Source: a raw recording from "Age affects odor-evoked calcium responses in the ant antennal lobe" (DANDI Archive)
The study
The authors image odour-evoked calcium signals in the antennal lobe of living clonal raider ants (Ooceraea biroi) and ask whether odour coding differs between young, nurse-like ants (about two weeks) and older, forager-like ants (about two months). Ants received five general odorants, two alarm pheromones or paraffin oil solvent; odours were at 3% or 48%.

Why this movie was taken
It is one trial of that collection, not chosen for what it shows: a 60-day-old worker given 48% 3-hexanone, a general odorant, triggered from 2.4 to 7.4 s. GCaMP6s (brighter when calcium rises) is in Orco-positive olfactory sensory neurons, whose axons end in the glomeruli. Two-photon, right antennal lobe; up is lateral, right is anterior. Top row: mean of 4 planes 25-70 µm deep; bottom: mean of 4 planes 85-130 µm deep; other glomeruli are missed. Left: fluorescence, contrast set per row. Right: dF/F against the first 3 volumes (dark grey none, brighter a rise, black a fall). 40 volumes, 1.21 s apart, 0-47.18 s; 0.385 µm per pixel. Planes are aligned in x and y only: depth shifts can cause flicker or bright and dark mottling, and bleaching slow dimming.

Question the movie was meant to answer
Does calcium in the olfactory sensory axons change around the odour, and if so where, when and for how long?

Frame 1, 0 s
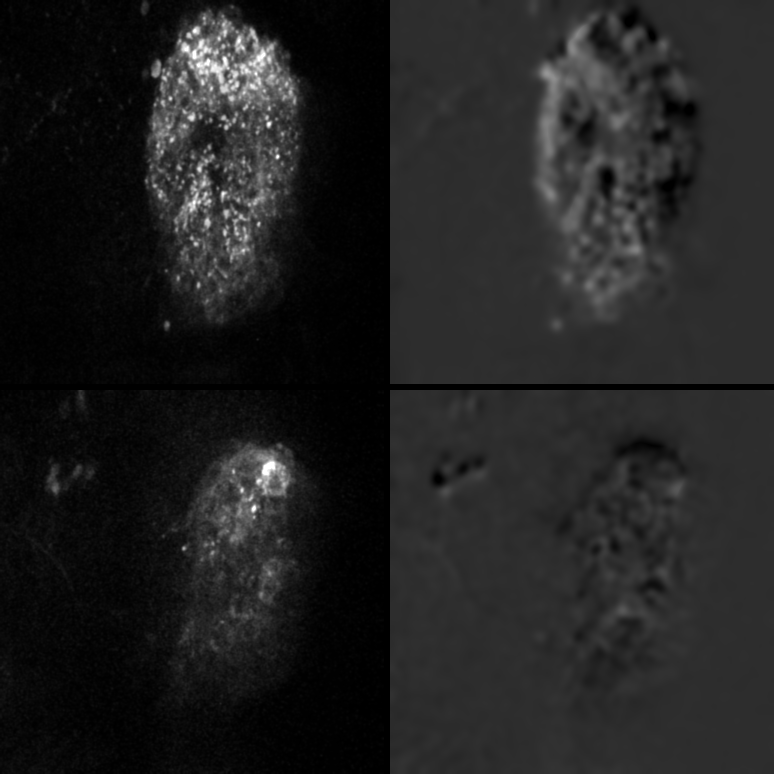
The antennal lobe is the ant's first olfactory relay. Sensory neurons in the antenna send axons here, and in insects generally those expressing the same odorant receptor converge on one glomerulus, where they synapse onto projection neurons and local interneurons. Odour opens receptor-Orco channels in the antenna, spikes travel down the axons, and calcium enters the terminals to drive transmitter release. GCaMP6s reports that presynaptic calcium, so 3-hexanone should be read out as a set of brightened glomeruli. Clonal raider ants have roughly 500 of them, and this trial samples only some.

Odour is still 2.4 s away, so the axons are at rest. Resting GCaMP fluorescence fills the shallower lobe with dense puncta, probably axon branches and terminals, around a dim core that probably holds few labelled axons. Deeper, the label is sparser, except for a bright ring near the lateral, anterior end, possibly one glomerulus with terminals concentrated at its rim.

The dF/F already shows rises along the posterior edge of the shallow lobe and falls along the anterior edge, with bright-dark pairs deeper. This pattern fits slight brain movement better than calcium change, so a real response should fill a glomerulus-sized patch and persist across volumes.

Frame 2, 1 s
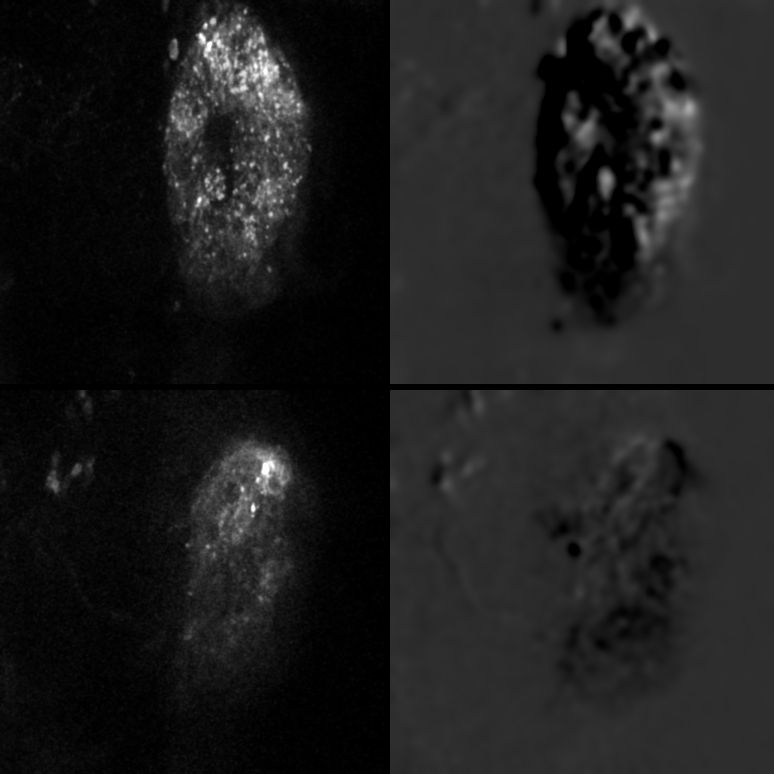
The antennal lobe moved before any odour arrived, and the sensory axons give no clear sign of having fired. The shallow lobe's posterior edge shifts about 7 µm anteriorly and its outline narrows, so dF/F falls across most of the lobe, most strongly along the posterior and medial margins, and rises along the anterior edge. This nearly reverses the 0 s pattern, as expected when both volumes contribute to the baseline, and supports the earlier reading of movement.

The shallow planes now probably cut a different depth: the dim core is sharper, and a rosette of puncta beside it appears as a compact dF/F rise. It could be one glomerulus coming into focus. Spontaneous firing is possible but less likely while its surroundings shift too. A glomerulus-sized patch alone is therefore not enough to identify a response.

The deep lobe moves much less, and its bright lateral-anterior ring remains. Muscle contraction or haemolymph pumping may have pushed the brain, but neither is visible here.

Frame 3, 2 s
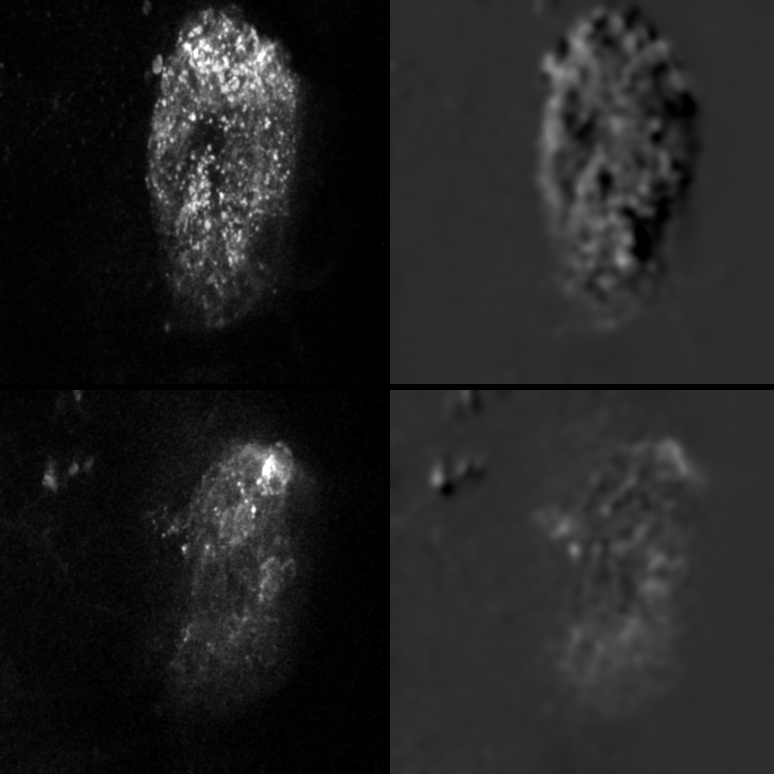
The antennal lobe has swung back posteriorly and its outline has widened again, so the sensory axons still give no convincing sign of firing. In the shallow planes dF/F now rises along the posterior margin and falls along the anterior one, reversing the 1 s pattern. The compact rosette beside the dim core is gone, and a dF/F dip takes its place. That supports the earlier focus explanation over a spontaneous burst, though a brief one cannot be excluded.

Deeper, a ring-like outline, possibly a second glomerulus, is clearer along the anterior side, and puncta appear at the posterior edge. Because these come with displacement, they more likely entered the planes than gained calcium.

The odour valve is triggered at about this moment, but vapour must still reach the antenna, so I take this as rest. This volume completes a baseline averaged over shifted positions, so later changes at the margins will deserve little trust.

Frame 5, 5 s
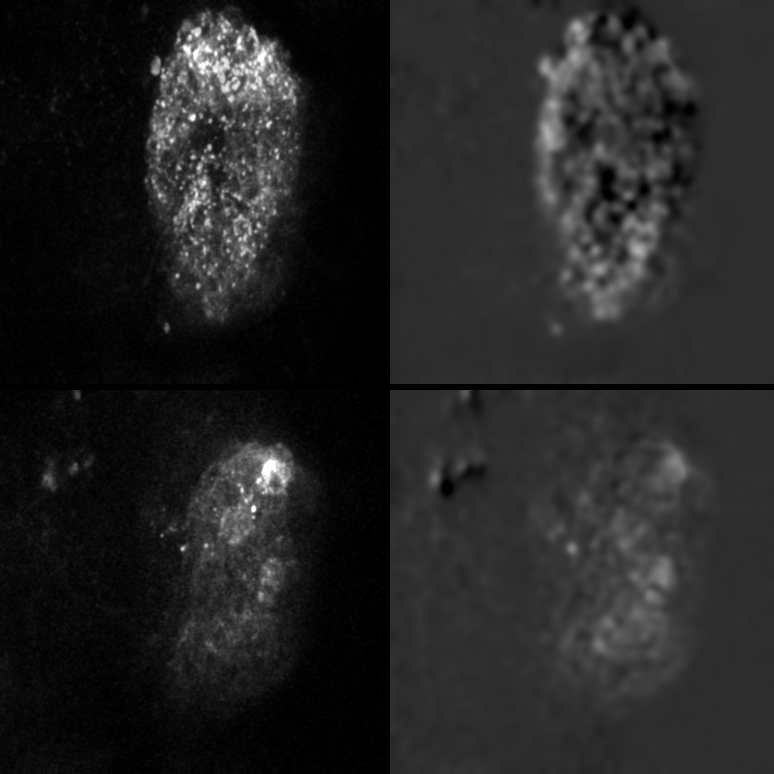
The sensory axons may be starting to respond to 3-hexanone, and only the deeper lobe gives a plausible sign. By 5 s dF/F in a compact, glomerulus-sized patch at the ring-like outline on the anterior side has risen from about 11% at 4 s to nearly 40%. A site in the lateral half of the lobe has gone from near zero to about 20%, with a weaker, diffuse rise around both. The lateral-anterior ring changes from a thin bright rim at 2 and 4 s to a fuller patch. If receptor-Orco channels are now driving spikes, calcium entering terminals within single glomeruli would look like this. The rises are modest and each is clear in only one volume, while the anterior ring's outline has also broken up, so a depth shift remains possible.

In the shallow lobe the medial end brightens by 4 s and stays so at 5 s, and the dark anterior-medial patch is replaced by rises. Persistence during odour favours calcium, but a separate spot appears just outside the lobe at the same time and the posterior rim and dip beside the core remain. The tissue has therefore probably settled at a new depth, and I would not call this a response yet.

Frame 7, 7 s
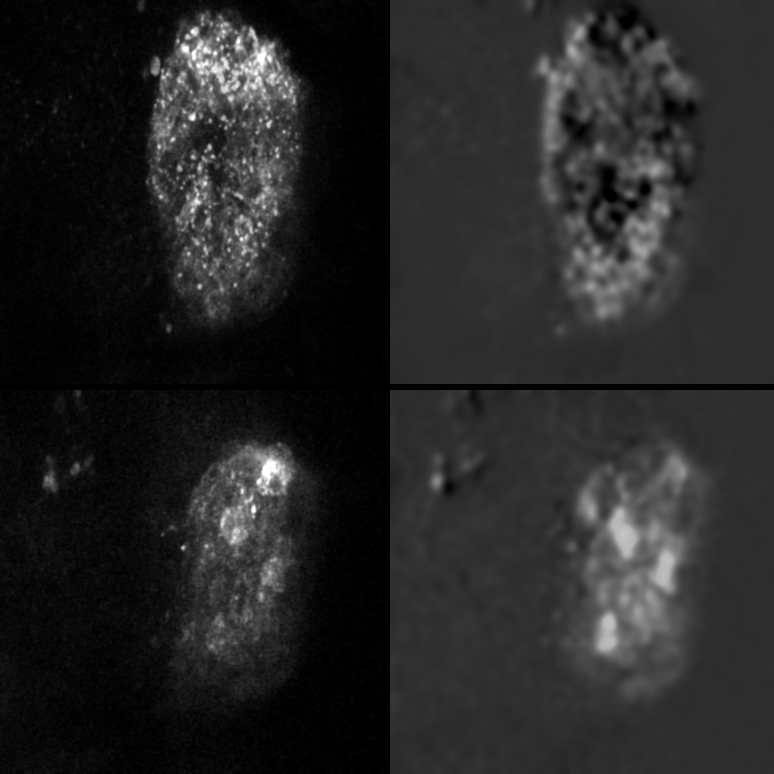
The sensory axons are now responding to 3-hexanone, and the response is strongest in a few deep glomeruli. From 5 to 7 s, dF/F climbs volume by volume in three glomerulus-sized patches: the anterior one suspected at 5 s, one in the lateral half of the lobe and one posterior-medial, which reach roughly 75-95%. Fluorescence also increases inside the lateral patch, while the deep lobe's outline barely moves. This favours presynaptic calcium over a depth shift, and strengthens the tentative 5 s reading.

Each patch probably collects axons sharing one odorant receptor that 3-hexanone activates. The gradual climb fits continued firing while GCaMP6s, a slow sensor, accumulates signal; rising vapour at the antenna could add to it. A weaker posterior-lateral patch and a diffuse rise between patches could be weaker responses or out-of-focus light.

The bright lateral-anterior ring gains only slightly, so its response is uncertain. The shallow lobe largely keeps its 5 s mottling, but its anterior and anterior-medial side brightens in each volume over the same seconds. This may be a shallow response, though earlier movement brightened the same side.

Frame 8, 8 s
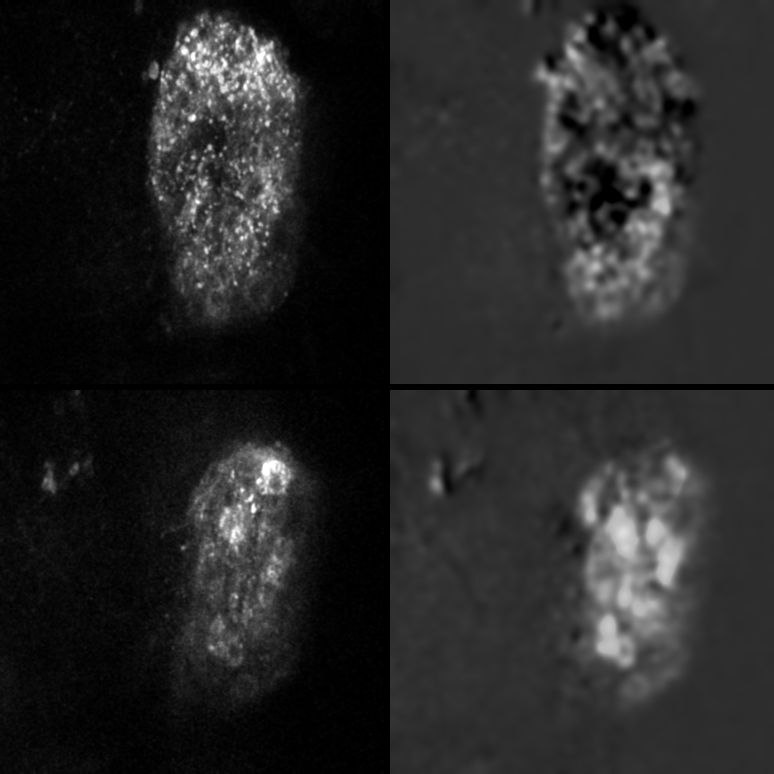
The sensory axons are still gaining calcium about a second after the odour trigger ended at 7.4 s, and more deep glomeruli have joined. The lateral, anterior and posterior-medial patches widen or brighten. A distinct patch appears beside the anterior one on its lateral side, and the diffuse central rise at 7 s resolves into several compact patches. This makes weak or late glomerular responses more likely there than out-of-focus light alone. A small ring now adjoins the posterior-medial patch, perhaps a neighbouring glomerulus with terminals at its rim.

Lingering vapour or slow receptor shut-off probably keeps the axons firing, and GCaMP6s lags behind calcium. Later recruitment could reflect less sensitive receptors reaching threshold.

Small dF/F dips just outside the posterior margin and sharper deep texture suggest a slight shift, so the newest, weakest patches are less secure. The shallow lobe keeps its mottling, but a glomerulus-sized patch on its anterior side now stands out, about 65% above rest after climbing in every volume since 5 s. That steady climb, in step with the deep glomeruli while the outline holds still, makes a shallow response plausible.

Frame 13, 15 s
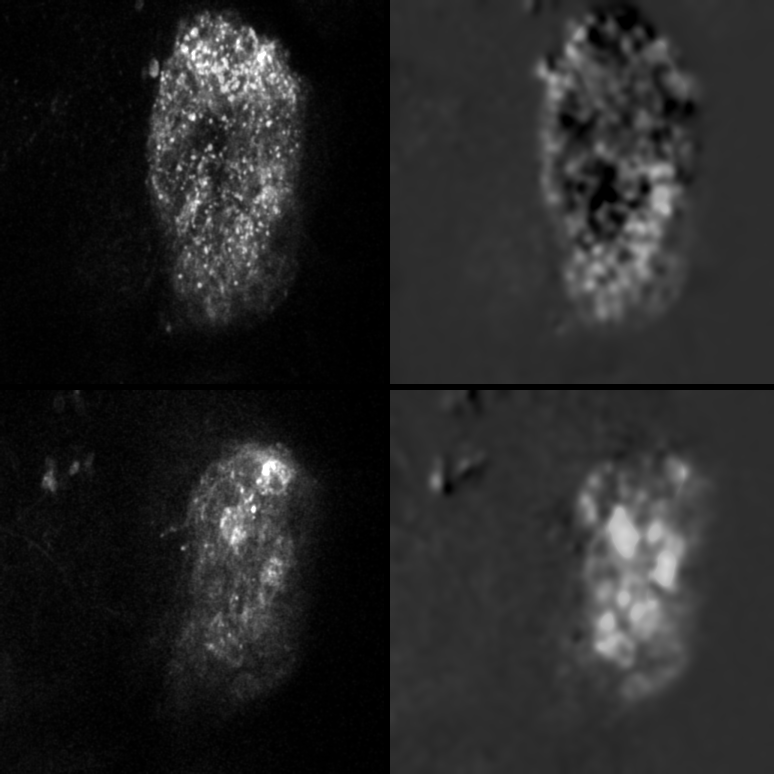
The sensory axons still hold raised calcium about 7 s after the odour trigger ended, but the response has stopped growing and is fading unevenly. Most deep glomeruli peak together at about 10 s. By 15 s the anterior one has lost little or nothing, whereas the lateral and posterior-medial ones have each lost roughly 15-20% of their peak and the patch beside the anterior one about a quarter. The lateral patch still looks strong mainly because it rose higher. The diffuse rise and the patches along the posterior margin also weaken.

GCaMP6s typically decays over a second or so, so the sensor alone is unlikely to account for this plateau. Residual 3-hexanone at this high dose may keep receptors open, or terminals may clear calcium slowly: in fly sensory neurons, calcium in the terminals outlasts the electrical response after intense odour pulses (PMC4994068). Different receptor affinities could explain the different decays.

The patch beside the anterior one and the central-medial patch last across every volume, so my 8 s caution about them can be relaxed. The lateral-anterior ring rose by about a fifth at 10 s and is falling again, so it probably responded weakly. The shallow anterior patch peaks near 80% at 10 s and fades alongside the deep glomeruli while the mottling around it stays fixed, which supports a real shallow response.

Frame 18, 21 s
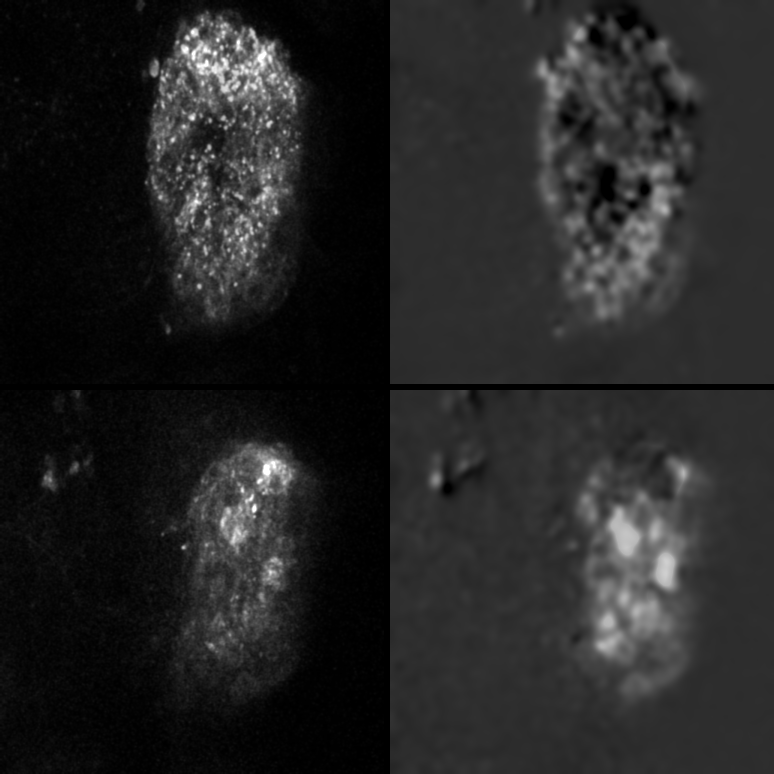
The sensory axons are losing calcium across most of the deep lobe, but about 13 s after the odour trigger ended the anterior glomerulus still holds most of its response. It remains at roughly 80-90% of its peak. The lateral and posterior-medial glomeruli and the central-medial patch are down to about two thirds, and the patch beside the anterior one is lower still. The lateral patch shrinks to a compact core that stays bright because it began highest. The decline spans several volumes while the outline barely moves, so falling presynaptic calcium explains it better than a shift, though bleaching may contribute. As residual 3-hexanone clears, axons with lower-affinity receptors would probably fall silent first. Slow calcium extrusion, differing between terminals, could give the same order.

The lateral-anterior ring is back to its resting brightness, and now pairs a bright anterior rim with a dip on its posterior side, which suggests some displacement. The shallow anterior patch also fades, to about 50%. The mottling there changes briefly at 16 s and then returns, but the patch resumes its slow decline afterwards, as the deep glomeruli do.

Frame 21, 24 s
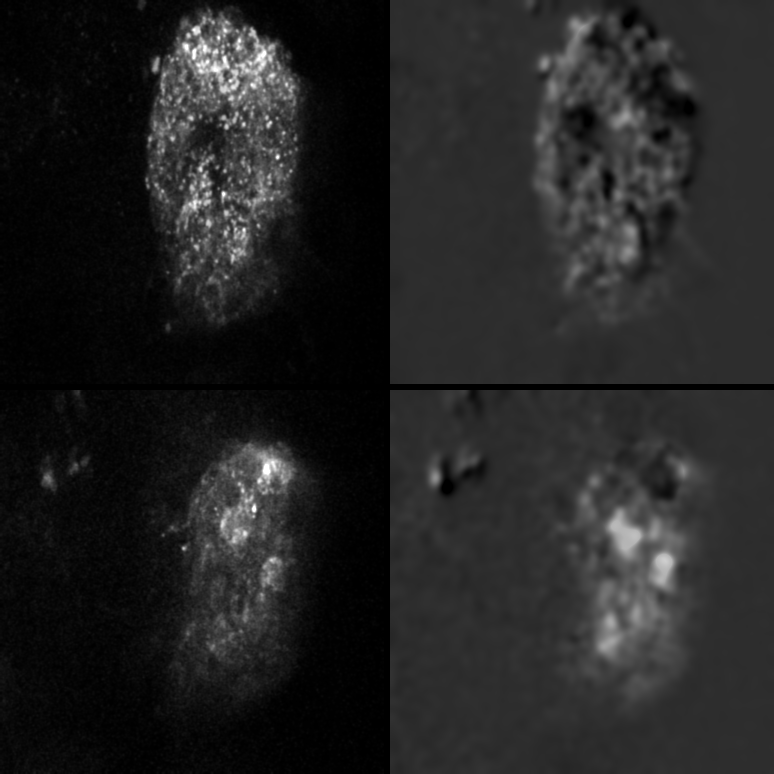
The two strongest deep glomeruli, lateral and anterior, still hold raised calcium about 17 s after the odour trigger ended, while the whole response keeps fading. From 21 to 23 s both of them, the patch beside the anterior one and the central-medial patches dim gradually, which fits axons falling silent as residual odour clears and terminals extrude calcium. The shallow anterior patch declines with them.

The brain then moves abruptly at 24 s. In the shallow lobe, the mottling held from 21 to 23 s rearranges within one volume: the dip beside the core shrinks, the broad medial rise collapses to one compact patch, and a ring-like outline appears near the medial end. New structure entering the planes points to a depth change. Part of the medial rise, present since 4 s, was therefore probably displacement, although its slow growth and fading until now also followed the odour response.

The deep anterior glomerulus now shows a clearer rim, so the deep planes probably shifted as well. The further dimming at 24 s therefore cannot all be credited to calcium, but both strong patches survive the shift, supporting a real, lasting response.

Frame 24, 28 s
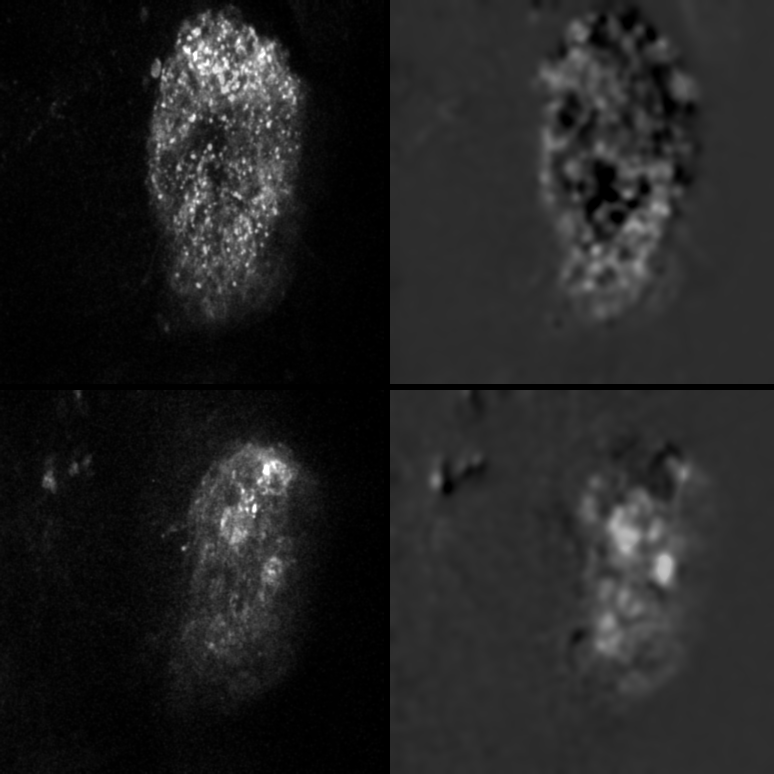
The sensory axons of the lateral and anterior deep glomeruli still hold raised calcium about 20 s after the odour trigger ended, and the posterior-medial patch remains weakly raised. Through 25 and 27 s both strong patches persist. By 28 s the anterior one has narrowed to a compact oval and the lateral one is less uniform but no dimmer than at 27 s.

The lobe has moved again, back to nearly the position it held before the 24 s jolt. In the shallow planes the dF/F dip medial to the dim core reopens within one volume, with rises around its medial and anterior sides, and the mottling again matches that of 21-23 s. The dip is therefore a mark of position. Local interneurons can suppress sensory terminals in other insects, but neither inhibition nor a late response is needed here.

The return also allows a fairer comparison than neighbouring volumes do. Against 21 s, at nearly the same position, the lateral, anterior and posterior-medial glomeruli and the shallow anterior patch have each lost roughly a quarter to a third of their signal. Continued calcium clearance would do this, with some bleaching possible.

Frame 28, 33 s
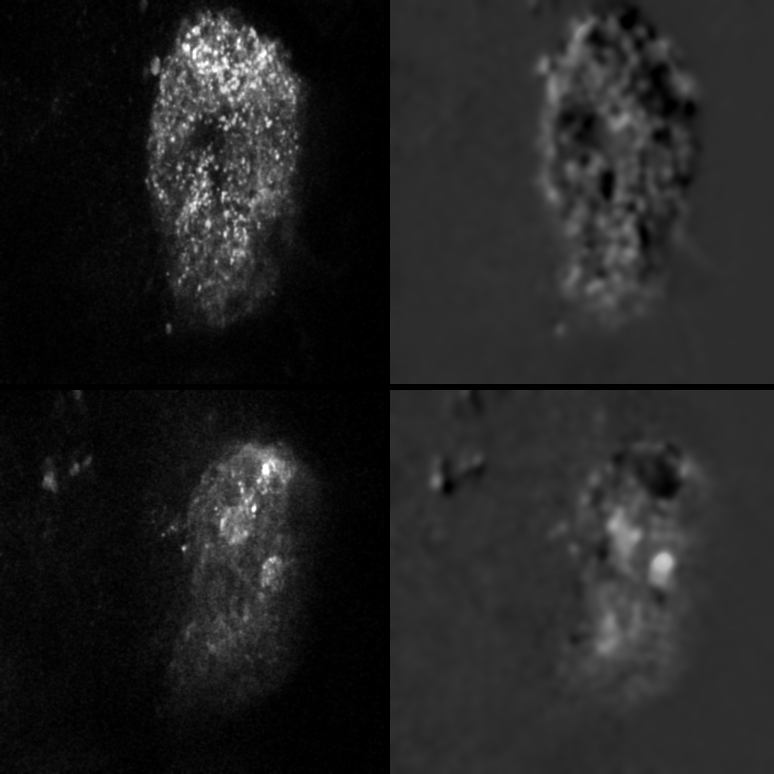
The sensory axons of the anterior and lateral deep glomeruli remain brighter than baseline about 25 s after the odour trigger ended, but calcium may no longer explain all of it. The anterior patch widens again at 29-30 s and is round and compact at 33 s, so its narrowing at 28 s was probably displacement rather than calcium clearance. The lateral and posterior-medial patches dim and the smaller central ones blend into a weak haze, as expected if axons are falling silent and terminals are extruding calcium.

The lateral-anterior ring has lost part of its posterior side, and a broad dF/F dip deepens there. The loss is gradual: the ring passed below its resting brightness soon after 21 s and has kept dimming through several changes of position. A depth shift may add to it, but slow drift, bleaching or a lowered resting calcium are also possible.

In the shallow lobe, the dip medial to the core shrinks by 29 s, holds until 31 s, then the mottling rearranges and the medial end narrows at 33 s. This step-like change supports brain movement over inhibition.

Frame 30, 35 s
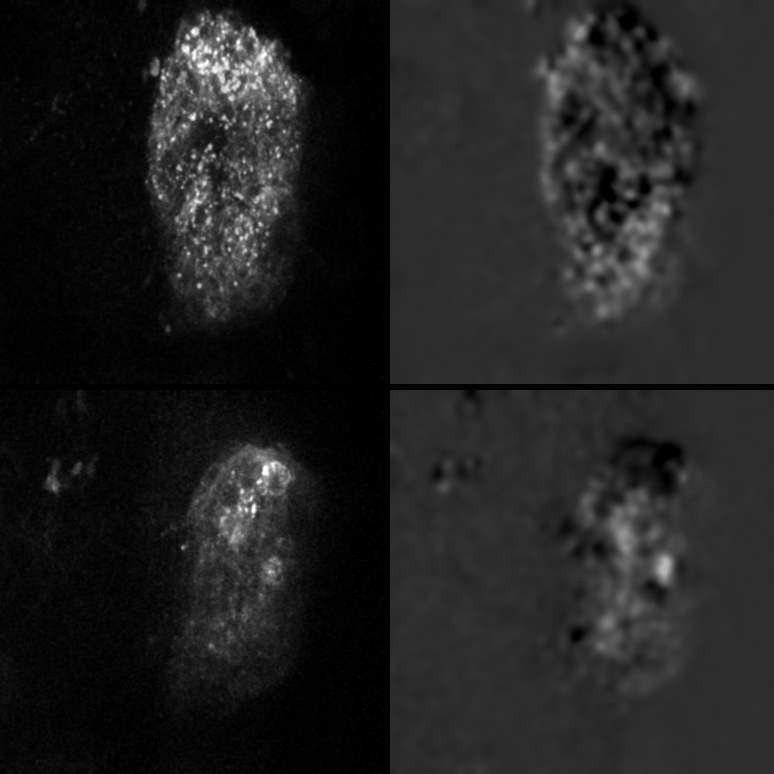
The antennal lobe has moved again, and the two strongest glomeruli still sit above baseline about 28 s after the odour trigger ended. At 34 s the deep anterior, lateral and posterior-medial patches are nearly as bright as at 33 s. By 35 s the anterior and posterior-medial patches are dimmer, the lateral one is smaller, and the anterior one has narrowed to an oval beside a dip. Calcium clearance alone would not reshape them this abruptly after a stable volume.

The lateral-anterior ring regains its full outline at 35 s, so its missing posterior side at 33 s was displacement. Yet its dF/F dip is now the darkest so far, about a fifth below rest, so incomplete structure was not the whole cause. Bleaching, drift or lowered resting calcium could each contribute.

In the shallow lobe the dip medial to the core reopens, bordered by medial and anterior rises, as at 28 s and before 24 s. The brain has probably returned to that earlier position, perhaps through recurring muscle contraction or haemolymph pumping, though neither is visible. The shallow anterior patch, about 50% above rest at 21 s in this position, is now below 30%, in line with continuing decay.

